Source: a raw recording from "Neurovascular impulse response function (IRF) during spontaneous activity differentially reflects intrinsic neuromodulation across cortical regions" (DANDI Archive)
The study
The authors image the dorsal cortex of awake, head-fixed mice during spontaneous activity, to ask whether the coupling between neuronal activity and blood changes depends on neuromodulators. Pupil, whisking and body movement track arousal.

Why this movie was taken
It is one resting-state recording of many, not chosen for what it shows; no stimulus, and no drug is stated. Female Thy1-jRGECO1a mouse with an implanted cannula; window over one hemisphere, anterior up (picture may be rotated or mirrored). Left: neuronal calcium (jRGECO1a). Middle: norepinephrine (GRAB-NE). Right: total haemoglobin (blood volume; dilating vessels brighten). Same field in each; grey is the pixel's clip median, brighter is more, darker less; outside is black. Ranges: calcium -4.5 to +7.9% dF/F, GRAB -3.0 to +4.5% dF/F, haemoglobin -3.0 to +3.4 uM. Clip 0 to 54 s, 181 frames, 0.3 s apart; in middle and right panels every other frame is interpolated. Single cells are not resolved. Fluorescence is corrected for haemoglobin absorption, but vessel artefacts can remain; motion and bleaching are uncorrected. Pupil (not shown) goes from 26 to 12% of eye diameter (recording median 16); small movements recur throughout. No spatial scale.

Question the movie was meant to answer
How do calcium, norepinephrine and blood volume vary over space and time at rest, and how do they relate to each other and to arousal?

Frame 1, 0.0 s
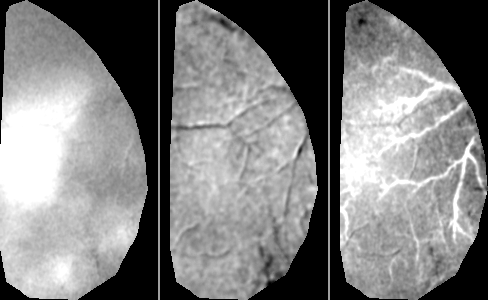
In this awake mouse's dorsal cortex, excitatory pyramidal neurons carrying jRGECO1a load with calcium when they fire, so the calcium signal reports pooled local activity. Locus coeruleus axons release norepinephrine across the sheet, reported by GRAB-NE. Pial arteries feed the tissue: in other work, active neurons and astrocytes relax arteriolar muscle within about a second or two, while norepinephrine can constrict vessels directly as well as change neuronal excitability. The recording asks how these influences combine as arousal drifts without a stimulus.

The clip opens with the cortex already active and regionally uneven. Neurons in a large medial territory, probably medial sensorimotor and adjoining parietal or retrosplenial cortex, are strongly active, with weaker patches posteriorly, while frontal and lateral cortex is less active though still above its median. Branching surface vessels entering from the lateral edge, probably middle cerebral artery branches, are dilated, and blood volume is also raised in the tissue beneath the active medial zone. That match suggests neurovascular coupling, although activity before the clip must have contributed. The trunk running to the midline is not engorged, fitting a draining vein. Norepinephrine is already raised across the whole sheet, about 1.8% above its median and most over the medial zone, which fits the wide pupil and raised body movement of these first 2 s. The paired dark and bright vessel edges there suggest motion or residual absorption, not local release.

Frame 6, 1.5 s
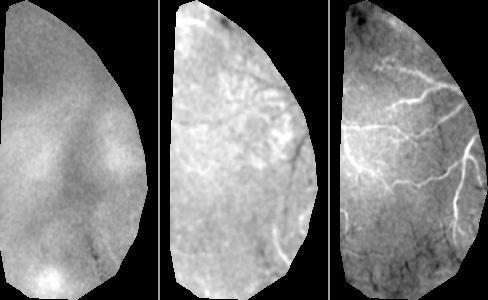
The medial pyramidal neurons hold their burst, flickering near the top of its range, until about 1.2 s, then drop by 1.5 s without a wave of spread, as firing falls and calcium is pumped out. Activity becomes patchy, with a weaker focus in lateral cortex, perhaps whisker or other somatosensory cortex, and another at the posterior edge.

Norepinephrine rises almost everywhere while those neurons are still firing, mainly between 0.6 and 1.2 s, strongest medially and frontally at the midline. This breadth suggests a brief locus coeruleus burst, perhaps with the body movement of these first seconds, though blood volume drops in the same step, so residual absorption could exaggerate it.

The lateral arteries narrow and tissue blood volume falls, most clearly posteriorly, while medial tissue stays relatively full. The fall begins before medial calcium drops, so lost medial drive probably did not start it; noradrenergic constriction, or recovery from activity before the clip, fits the order better. The midline trunk and a nearby medial vessel now brighten, fitting delayed venous filling, though motion could mimic this.

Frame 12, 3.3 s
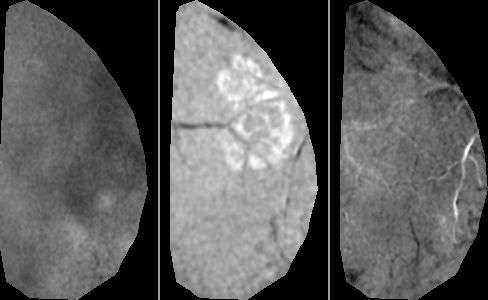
Posterior pyramidal neurons, probably in visual cortex, fire a brief local burst: calcium is high from 1.8 to 2.4 s, its focus shifting between samples, and is largely gone by 3.0 s. The hemisphere then quiets, with lateral cortex below its median and only a small posterolateral focus left at 3.3 s.

Norepinephrine ebbs slowly from its peak but stays about 2% above its median everywhere, fitting a locus coeruleus burst that is still clearing. The frontolateral patches instead sharpen in place, with vessel-like borders. Release from widely branching axons would hardly draw such outlines, so this is more likely a motion or haemoglobin-correction artefact.

Most arteries and the medial tissue lose blood volume, mainly from 1.8 to 3.0 s, following the faded medial activity as arterioles regain tone, perhaps helped by the norepinephrine that remains. The posterolateral artery stays dilated, but posterior tissue stays slightly below its median, so the posterior burst has not visibly drawn in blood. The midline trunk faded as fast as the arteries, weakening my slow venous-filling reading; it may be arterial or shifted by motion.

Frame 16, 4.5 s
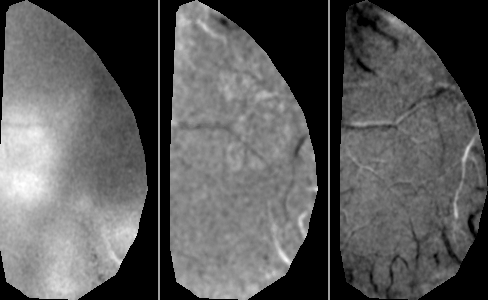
Pyramidal neurons re-enter a strong medial burst, arriving region by region. Frontal and lateral neurons activate weakly at 3.9 s and lateral ones fall silent by 4.2 s as posterior, probably visual, cortex rises; by 4.5 s the medial territory active at the start fires strongly again while lateral cortex stays low. Body movement and whisking also rise in the 2 s around this burst, so movement-linked drive may recruit it. At 0.3 s per frame, this could be successive recruitment through corticocortical or thalamic connections, or separate regional bursts.

Norepinephrine keeps falling, to about 1% above its median, so this burst begins as the surge of about 3 s earlier wanes rather than on a new one. The frontolateral patches fade progressively rather than flickering, which weakens my motion explanation: local release or uneven sensor expression is possible, though unproven.

Medial blood volume has not visibly risen, as expected if arterioles lag neurons by about a second. Frontal vessels lose volume while the posterolateral artery stays dilated. The midline trunk shows paired bright and dark edges, fitting slight brain motion with the movement, and a posterolateral vessel outline enters the calcium signal at 4.5 s, so residual absorption may contribute there.

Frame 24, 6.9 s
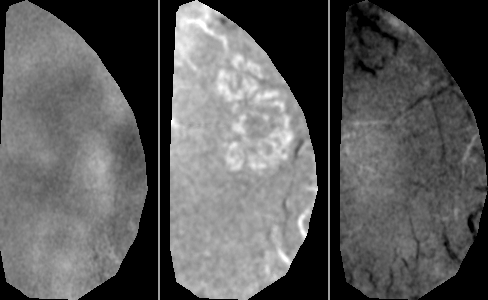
The medial pyramidal neurons' burst has now drawn in blood: tissue volume swells beneath them by 5.4 s, about 0.9 s after their strong firing and sharpest over the same territory, supporting neurovascular coupling. Posterior, probably visual, neurons join them, peaking at 5.1–5.4 s, and posterior tissue rises too, though less. Medial calcium fades by 6.0 s. A weaker focus then appears in lateral, perhaps somatosensory, cortex and shifts position until 6.9 s, through spreading recruitment or successive local bursts.

Norepinephrine stays about 1% above its median as the burst starts, then climbs broadly to about 2% by 6.6 s, so it follows the firing rather than launching it. Blood volume falls across most of the cortex from 5.4 to 6.6 s, even posteriorly despite the recent burst there, leaving only a faint medial excess. Lost neuronal drive and noradrenergic constriction could both contribute, though residual absorption may inflate the norepinephrine rise.

The frontolateral rings return in place as blood volume reaches its lowest so far, without matching haemoglobin rings, so uneven sensor expression with a haemoglobin-correction error is as plausible as local release.

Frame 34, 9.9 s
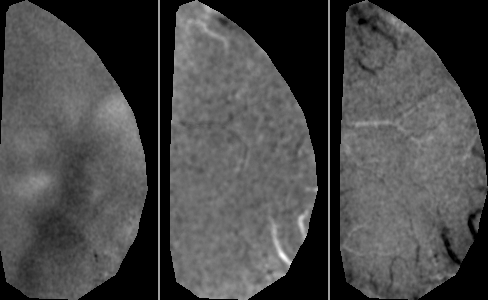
Pyramidal neurons now fire in brief bursts that move between regions: a lateral focus at 7.2 s beside quiet anterolateral cortex, medial cortex at 7.8 s while lateral neurons are quiet, posterior and then posteromedial foci, probably visual or retrosplenial, at 8.1 and 8.4 s, then a lateral strip at 9.0 s. That strip broadens by 9.3 s, probably as somatosensory neurons recruit neighbours, and quiets by 9.6 s, leaving small medial and frontolateral foci by 9.9 s.

Norepinephrine stays raised until about 7.8 s, then declines across the hemisphere to about its median. Blood volume refills broadly between 7.8 and 8.4 s, beyond the area of the medial burst and while norepinephrine is still elevated, then falls again by 9.6 s as norepinephrine declines. Easing constriction may help the refill, but norepinephrine alone explains neither change.

The frontolateral rings were brightest when blood volume was lowest and vanish as it recovers, so fixed sensor expression alone is insufficient and haemoglobin-correction error is likely. Posterolateral vessels show opposite changes in GRAB-NE and haemoglobin, fitting such residual absorption.

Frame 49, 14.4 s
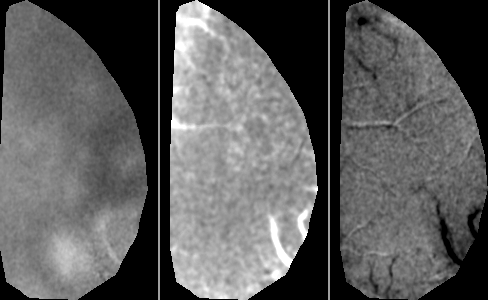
Pyramidal neurons keep passing activity between regions, punctuated by broad medial bursts. The largest, at 10.5 s, joins medial and frontal cortex and comes with the strongest body movement so far, so movement-linked drive may recruit this territory. A posterior, probably visual, focus and a band toward lateral cortex follow at 11.4 s, and medial neurons fire again at 12.0 and 13.2 s. The balance reverses by 13.8 s, when medial neurons fall below their median while central-lateral neurons, perhaps somatosensory, fire strongly. At 14.4 s that focus has gone and posterior neurons fire most, with medial ones. Shifting thalamic or corticocortical drive could produce this alternation.

These bursts draw in no clear matching patch of blood, but haemoglobin recovers hemisphere-wide about 0.6 s after the medial firing at 12.0 and 13.2 s. GRAB-NE rises broadly with each medial burst, at 10.8, 12.0, 13.2 and 14.4 s, as haemoglobin falls, with recovery between. The posterolateral vessels mirror this, and their outline even enters the calcium signal at 12.0 and 14.4 s, so motion or residual absorption probably contributes. The broader frontal rise at 14.4 s could be real norepinephrine release, if it persists.

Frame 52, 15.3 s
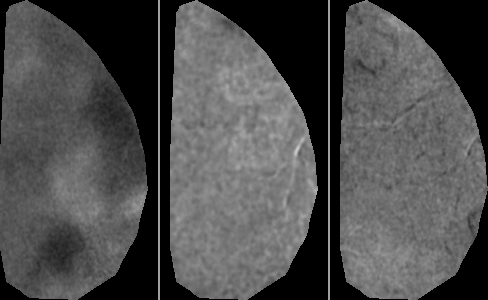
Posterior pyramidal neurons, probably in visual cortex, swing from a burst to near silence. Their calcium peak shifts toward the posterior edge at 14.7 s, then a compact patch at almost the original site falls well below its median at 15.0 s and stays low. Decay from a burst would only return calcium to baseline, so ongoing firing there has probably dropped too, through local inhibition, adaptation or lost thalamic drive. Lateral neurons fire as the burst wanes, at 14.7 s. Their focus shrinks and shifts posteriorly to the edge by 15.3 s, leaving quiet cortex anterior to it, while central neurons rise modestly.

GRAB-NE halves by 15.0 s, frontally too, as haemoglobin recovers, though it stays above its median. The frontal rise I thought might be real release did not persist; a brief pulse with the 14.4 s burst remains possible, but residual absorption or motion could also produce it. Posterior tissue refills slightly above its median at 15.0 s, perhaps following the posterior burst, but within a broad recovery that coupling alone cannot explain.

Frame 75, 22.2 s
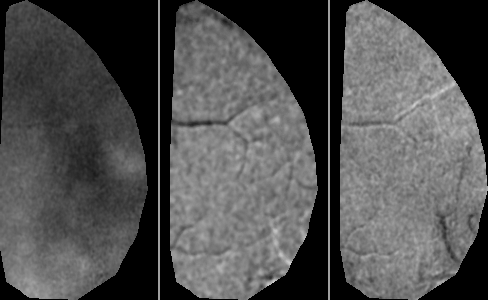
Pyramidal firing flickers between lateral and medial cortex, each burst lasting one or two samples. Lateral neurons, perhaps somatosensory, fire at 15.9 s and as a strong compact lateral-central burst at 16.5 s, then are deeply quiet by 16.8 s while a strip medial to them stays active. Medial and posterior neurons fire broadly at 17.4 s, and a small posterior focus remains at 17.7 s inside otherwise quiet, probably visual, cortex. Neurons at the lateral edge fire at 18.0–18.6 s, but fall well below their median at 19.5–19.8 s as the medial territory fires. After a compact anterolateral focus at 21.3 s and a posterior one at 21.6 s, medial neurons fire their strongest burst of this stretch at 21.9 s; only lateral and posterior foci remain at 22.2 s, with frontal cortex quiet. Shifting thalamic or corticocortical drive probably underlies this alternation.

Blood volume rises hemisphere-wide at 18.0, 20.4 and 22.2 s, each within about 0.6 s of a medial burst. Coupling may contribute, but the filling extends well beyond the active territory, even into quiet frontal cortex at 22.2 s.

GRAB-NE swings hemisphere-wide, high during the medial bursts at 17.4 and 19.8 s. It falls together with haemoglobin at 16.2 and 18.6 s, so a simple inverse absorption error cannot explain every swing. Reversing vessel contrast still implicates motion, leaving norepinephrine release uncertain.

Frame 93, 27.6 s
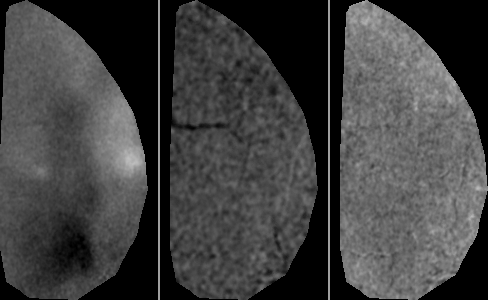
A compact posterior territory, probably visual cortex, switches on and off as a unit within a sample or two: its pyramidal neurons fall well below their median at 24.9, 25.5, 26.1–26.7 and 27.6 s, with firing or recovery at 24.3, 25.2, 25.8 and 27.0–27.3 s between. Its recurring, well-bounded outline suggests a shared thalamic drive being briefly withdrawn, or local inhibition. Lateral neurons, perhaps somatosensory, fire in several of these quiet spells, at 24.9, 26.1 and near the edge at 27.6 s. Medial neurons fire strong broad bursts at 23.1, 25.8 and 27.0 s, and posterior neurons recover with each, while lateral-central cortex is low at 25.8 s. Body movement is high as the first of these bursts occurs, which may help drive it.

GRAB-NE rises in two separate pulses, at 25.8 and 27.0 s, each with a medial burst, falling between them and then below its median at 27.6 s. Release with arousal is possible, but haemoglobin mirrors both pulses, dropping at 25.8 and 27.0 s and recovering by 26.4 and 27.6 s, and posterolateral vessels are dark in one and bright in the other, so residual absorption probably contributes. Both recoveries follow a medial burst by about 0.6 s, yet they spread across the hemisphere, so local coupling alone cannot explain them.

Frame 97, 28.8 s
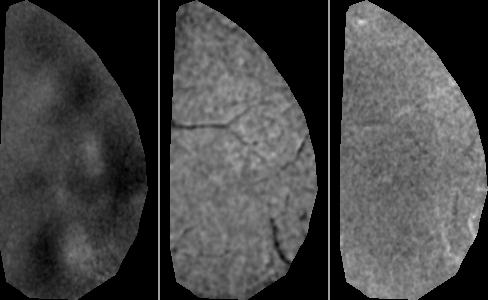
Pyramidal neurons in lateral and posterior cortex trade activity within single 0.3 s steps. The lateral-edge focus, perhaps somatosensory, shrinks at 27.9 s as a band of firing links lateral-central cortex to the posterior, probably visual, territory. That territory drops deeply again at 28.2–28.5 s while a lateral strip, then the anterolateral edge, fires. By 28.8 s lateral cortex is low, leaving a small lateral-central focus where neurons had just been quiet, and the posterior territory has recovered only on its lateral side. Thalamocortical rhythms with alternating excitation and inhibition could cause this; in other work, awake mouse visual cortex shows spontaneous bouts near 5 Hz (PMC12894671), though their source is debated. Such rhythms would outpace this sampling, so quiet spells could conceal still briefer bursts.

GRAB-NE rises hemisphere-wide between 28.2 and 28.8 s as calcium falls, so any norepinephrine release accompanies quieting here, not a medial burst. Medial blood volume stays slightly below its median, while lateral tissue rises a little and posterolateral vessels stay full, perhaps sustained by the lateral firing; their inverse outlines in GRAB-NE again suggest residual absorption.

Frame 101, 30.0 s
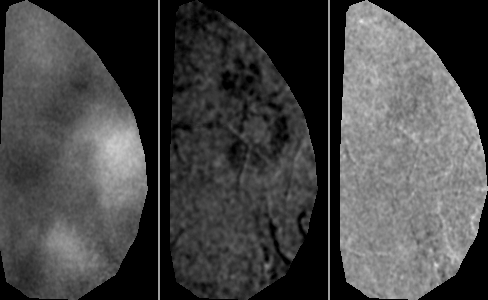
Lateral pyramidal neurons, perhaps in somatosensory cortex, fire two bursts about 0.9 s apart. A compact anterolateral focus at 29.1 s gives way to low lateral calcium by 29.4 s, then firing rebuilds from 29.7 s into a broader, stronger burst reaching the lateral edge at 30.0 s. Renewed thalamic drive after brief inhibition could explain this. Posterior, probably visual, neurons now fire with them while medial cortex quiets, so the lateral-posterior alternation I described is not fixed.

GRAB-NE falls well below its median hemisphere-wide between 29.4 and 30.0 s, reversing the rise at 28.8 s. Such a drop probably outpaces much of norepinephrine's clearance and unbinding from the sensor, and posterolateral vessels flip contrast oppositely to haemoglobin, so motion or residual absorption probably contributes. Blood volume rises broadly, frontal and medial tissue included, so the latest lateral burst is too recent and too local to explain it. Frontolateral patches return dark as haemoglobin peaks, the inverse of their bright phases at low blood volume, again fitting a correction error there.

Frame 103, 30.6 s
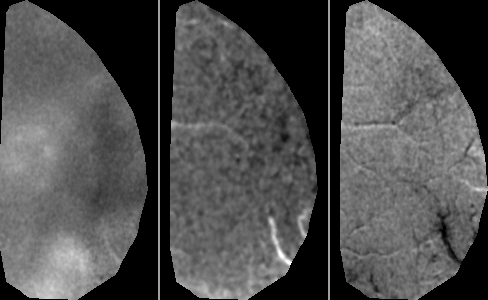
Pyramidal firing shifts from lateral to medial cortex within one sample. The strong lateral, perhaps somatosensory, burst is largely gone by 30.3 s as medial and frontal neurons rise broadly. By 30.6 s frontal cortex has quieted, leaving a medial focus opposite low lateral cortex, so the medial-lateral opposition returns. Posterior, probably visual, neurons fall to about their median at 30.3 s and fire again at 30.6 s, nearer the posterior edge, fitting renewed thalamic drive. Such a steep lateral fall is fast for calcium clearance and the indicator's decay, so residual artefact may exaggerate it.

GRAB-NE recovers hemisphere-wide toward its median, least frontolaterally, while blood volume falls. The posterolateral vessel and midline trunk turn bright in GRAB-NE and dark in haemoglobin, and vessel outlines enter the calcium signal, so residual absorption or motion probably contributes; norepinephrine release remains unproven. The lateral burst has not visibly refilled its tissue, but 0.6 s is early for arteriolar dilation.

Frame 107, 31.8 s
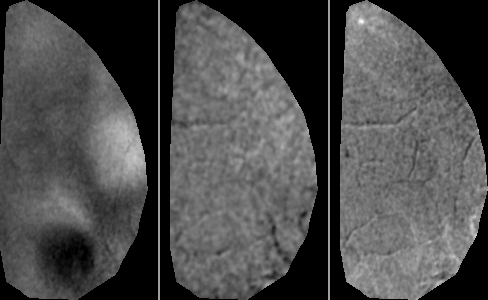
Posterior pyramidal neurons, probably in visual cortex, fire toward the posterior edge at 30.9 s, then fall silent as one compact patch, dipping at 31.5 s and deepening by 31.8 s. Neurons along its anterior margin stay active as a curved strip, perhaps in higher visual or parietal areas, so the silencing respects a regional border and fits local inhibition or withdrawn thalamic drive. Lateral cortex does the reverse: a compact patch drops at 31.2 s while medial cortex also quiets, so these territories can fall together. Firing then spreads from the anterolateral edge at 31.5 s into a strong lateral burst by 31.8 s.

Posterior tissue gains blood about 1.2 s after its burst, as neurovascular coupling would predict, but lateral tissue shows no clear refill 1.8 s after the burst at 30.0 s.

GRAB-NE rises gradually, most frontolaterally, while frontal blood volume falls. The midline trunk is now dark in both signals, which fits motion better than inverse absorption there.

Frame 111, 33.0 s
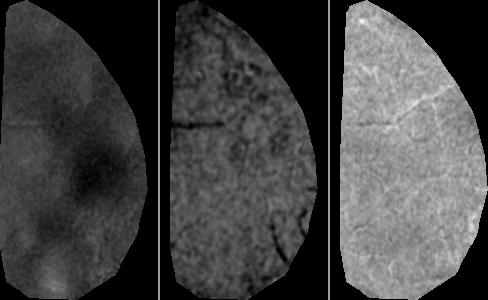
Lateral pyramidal neurons, perhaps somatosensory, are alternating between firing and silence: after the 31.8 s burst they are deeply quiet at 32.1 s, fire as a weaker band shifted posteriorly at 32.4 s, then fall quiet again, leaving a compact low patch at 33.0 s. Posterior, probably visual, neurons stay low until 32.4 s and recover by 32.7 s with a modest medial rise, before activity subsides widely. The lateral drops have a regional outline without vessel tracery, so artefact explains them less well than I suggested at 30.6 s. Alternating thalamocortical excitation and inhibition is plausible, but sampling may hide its true rate.

Lateral arterial branches fill at 32.4 s, and tissue across the hemisphere follows by 33.0 s. This suits arteriolar dilation about a second after the lateral burst, though its breadth suggests a shared drive too.

GRAB-NE is highest at 32.4 s, then falls well below its median, lowest frontally. Filling starts before that fall, so easing noradrenergic constriction did not initiate it; the steep fall as blood volume rises may include residual absorption.

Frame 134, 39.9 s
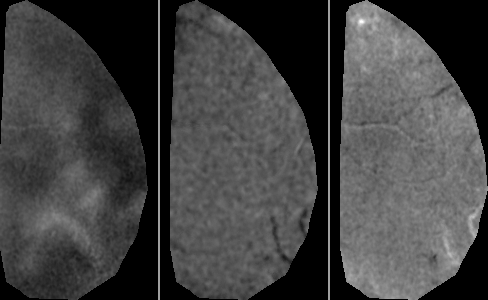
Pyramidal neurons swing between strong regional firing and the deepest quiet of the clip so far. Lateral neurons, perhaps somatosensory, fire strongly at 33.9 s; calcium then sinks across the hemisphere at 34.5–35.1 s, lowest laterally and, by 35.1 s, in posterior, probably visual, cortex. So shared a trough suggests withdrawal of a common drive. At 35.4 s lateral-central neurons fire toward the edge between those two quiet patches, and by 36.6 s frontolateral and posterior foci surround a low lateral-central patch. At 37.2 s visual cortex is silent inside an active margin; at 37.5 s firing fills medial and posterior cortex while lateral cortex is silent, and it is over by 38.1 s. Visual cortex is quiet again at 39.6–39.9 s inside an active arc resembling the 31.8 s strip, so this regional boundary recurs.

Blood volume drops by 34.2 s, refills by 36.6 s, dips, then rises by 38.4 s, 0.9 s after the burst began. That timing fits neurovascular coupling, but silent lateral tissue fills too, implying shared drive.

GRAB-NE shows no surge at 37.5 s, unlike at 19.8 and 25.8 s, so high norepinephrine signal is not a consistent partner of medial bursts, though interpolation could blunt a brief pulse. Dark frontolateral patches are strongest at 38.4 s, with the highest haemoglobin of this stretch, and weaker at 36.6 s.

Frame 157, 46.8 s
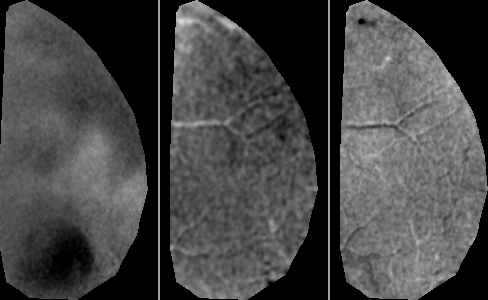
Pyramidal activity alternates between broad medial and lateral bursts. Medial neurons fire at 40.5 s while lateral cortex is low; posterior, probably visual, neurons are then deeply quiet at 41.1–41.4 s, and lateral neurons, perhaps somatosensory, fire a very strong burst at 41.7 s and a strip-shaped one at 43.2 s. The balance reverses at 44.4 s, and medial neurons fire strongly at 44.7–45.0 s. The sheet falls quiet at 45.6 s, but medial neurons fire again at 45.9–46.2 s, as body movement and whisking rise. At 46.8 s lateral neurons recover while visual cortex is silent as one compact patch. Shifting thalamic or corticocortical drive could explain these exchanges.

Lateral tissue fills at 42.6–43.2 s while medial and posterior tissue does not, about 0.9–1.5 s after the 41.7 s burst: a regional match that supports neurovascular coupling. Blood volume then falls widely at 44.4 s, least laterally, and refills across the hemisphere by 45.0–45.6 s, within a second of the medial burst; that breadth implies shared drive.

GRAB-NE rises frontally and falls laterally at 44.4 s as blood falls. The midline trunk is bright in GRAB-NE and dark in haemoglobin from 43.2 s, favouring residual absorption over the motion I proposed at 31.8 s; norepinephrine release remains uncertain.

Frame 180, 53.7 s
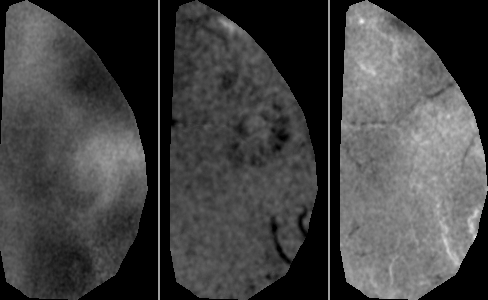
Lateral pyramidal neurons, perhaps somatosensory, fire repeated bursts through this stretch, at 47.4 s, weakly at 51.6 s, most strongly at 52.8 s with anterolateral neurons following at 53.1 s, and again at 53.7 s. Between them medial neurons fire at 48.6 s and the cortex fires broadly at 49.2 s, as body movement and whisking peak. Posterior, probably visual, neurons fall silent briefly at 50.4, 51.6, 52.2–52.5 and 53.1–53.4 s, with firing at their anterior margin at 50.4 s. Most of the sheet is deeply quiet at 52.2 s, so renewed thalamic drive could launch the 52.8 s burst.

Lateral tissue fills most at 48.0–48.6 s, about a second after the 47.4 s burst, as local coupling would predict. Blood volume dips at 49.2 s and refills widely by 50.4 s, 1.2 s after the broad burst. Lateral tissue is full again by 52.2 s, before the strong lateral burst, and stays fuller than medial tissue to 53.7 s; only that persistence could reflect the burst.

GRAB-NE falls after 49.2 s, returns to about its median near 51.0 s, then stays about 1% below it, while posterolateral vessels stay dilated. Movement stops after about 50 s, so waning norepinephrine may ease constriction, but the pupil has been this small since about 36 s and does not time the fall. These vessels also appear dark in GRAB-NE, indicating residual absorption, and bleaching could contribute.

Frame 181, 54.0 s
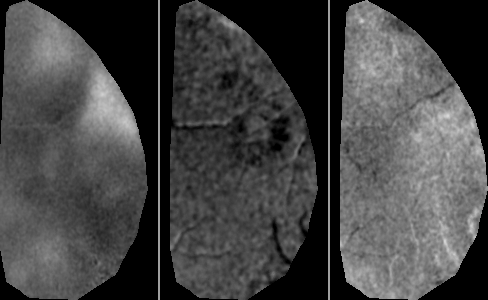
Lateral pyramidal neurons hand firing to their anterior neighbours within one 0.3 s sample. The lateral burst of 53.7 s, perhaps somatosensory, falls to about its median, while anterolateral cortex goes from deeply quiet to a strong burst reaching the lateral edge. A weaker frontal focus appears, cortex medial to the burst dims, and posterior, probably visual, neurons recover from silence. So many simultaneous reversals fit a shift in thalamic or corticocortical drive better than a wave creeping through tissue, though the sampling could hide fast spread.

Lateral tissue stays full of blood, but this filling preceded the anterolateral burst, so it reflects earlier activity or shared drive; any response to the new burst would fall after the clip.

GRAB-NE remains below its median and slightly lower frontally, with no surge accompanying the burst. The midline trunk and posteromedial vessels now show paired bright and dark edges, and the trunk faintly enters the calcium signal, so I discounted motion too far at 46.8 s; a small movement is likely.

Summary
In this awake mouse, pyramidal neurons fire in brief regional bursts, and their vessels answer about a second later on top of larger hemisphere-wide swings, while locus coeruleus axons can release norepinephrine across the whole sheet. At 0.0 s medial neurons fire strongly, with dilated arteries, raised norepinephrine and a wide pupil. Norepinephrine peaks at 1.2 s as blood volume begins to fall, and a second medial burst at 4.5 s refills matching tissue by 5.4 s. Activity afterwards moves between medial, lateral (perhaps somatosensory) and posterior (probably visual) cortex, usually within one or two 0.3 s samples, with deep local silences (27.6, 33.0 s) and a shared trough at 34.5–35.1 s. Blood volume often rises hemisphere-wide about 0.6 s after medial bursts (17.4, 37.8, 44.7 s); lateral filling at 42.6–43.2 and 48.0–48.6 s follows lateral bursts. GRAB-NE is mostly uniform, highest in the first 8 s, and ends low. Shifting thalamic or corticocortical drive probably routes the bursts, though no input was recorded.

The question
The movie answers this partly. Calcium is the most regional and fastest signal; GRAB-NE is broad; blood volume combines shared swings with local responses. Once the shared part is removed, local calcium predicts local blood volume best about 0.9 s later (r about 0.3), so coupling persists through the clip although shared swings often hide it. Earlier work likewise splits cortical blood signals into a local neural part and a global part that follows the pupil (PMC4922613). Movement matters: medial calcium follows body movement and whisking in 2 s averages (r about 0.6–0.7), while lateral calcium does not. GRAB-NE falls with the pupil over the clip (r about 0.9), which fits falling arousal, but bleaching would look similar, and a sensor unable to bind norepinephrine, in another mouse, drifts by up to about 2%. Norepinephrine's vascular role stays unresolved: blood volume fell after the 1.2 s peak, as constriction predicts, but over the hemisphere the fast swings of the two signals are only weakly inverse (r about -0.3), and posterolateral vessels invert almost completely (r about -0.9), a sign of residual absorption there.

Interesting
1. Posterior neurons repeatedly fall silent as one compact patch (15.0, 27.6, 31.8, 41.1, 46.8 s), sometimes inside an active margin (31.8, 39.9 s). About 20 such silences occur, none before 15 s, when the pupil was wider, and none seen to last beyond about 0.9 s. Local inhibition, withdrawn thalamic drive or a roughly 5 Hz visual rhythm sampled too slowly could cause them. I am confident of the pattern, not the cause. Retinotopic mapping, faster imaging and thalamic or interneuron recordings would test it.

2. Medial bursts pair with posterior firing (r about 0.5) and with movement. Lateral cortex is often low at those moments (19.8, 37.5, 44.4 s), but overall medial and lateral activity is nearly uncorrelated, so this is occasional opposition rather than a fixed rule. I am moderately sure. Full recordings aligned to single movements, then focal silencing, would test it, with motion artefact checked.

3. Frontolateral GRAB-NE patches return in place, bright when blood volume is low (3.0, 7.2 s) and dark when it is high (30.0, 38.4, 41.4 s). Local release is possible, but uneven expression combined with absorption error is likelier. Confidence in release is low. A ligand-insensitive GRAB control, expression histology and adrenergic blockade of the sensor would separate these.

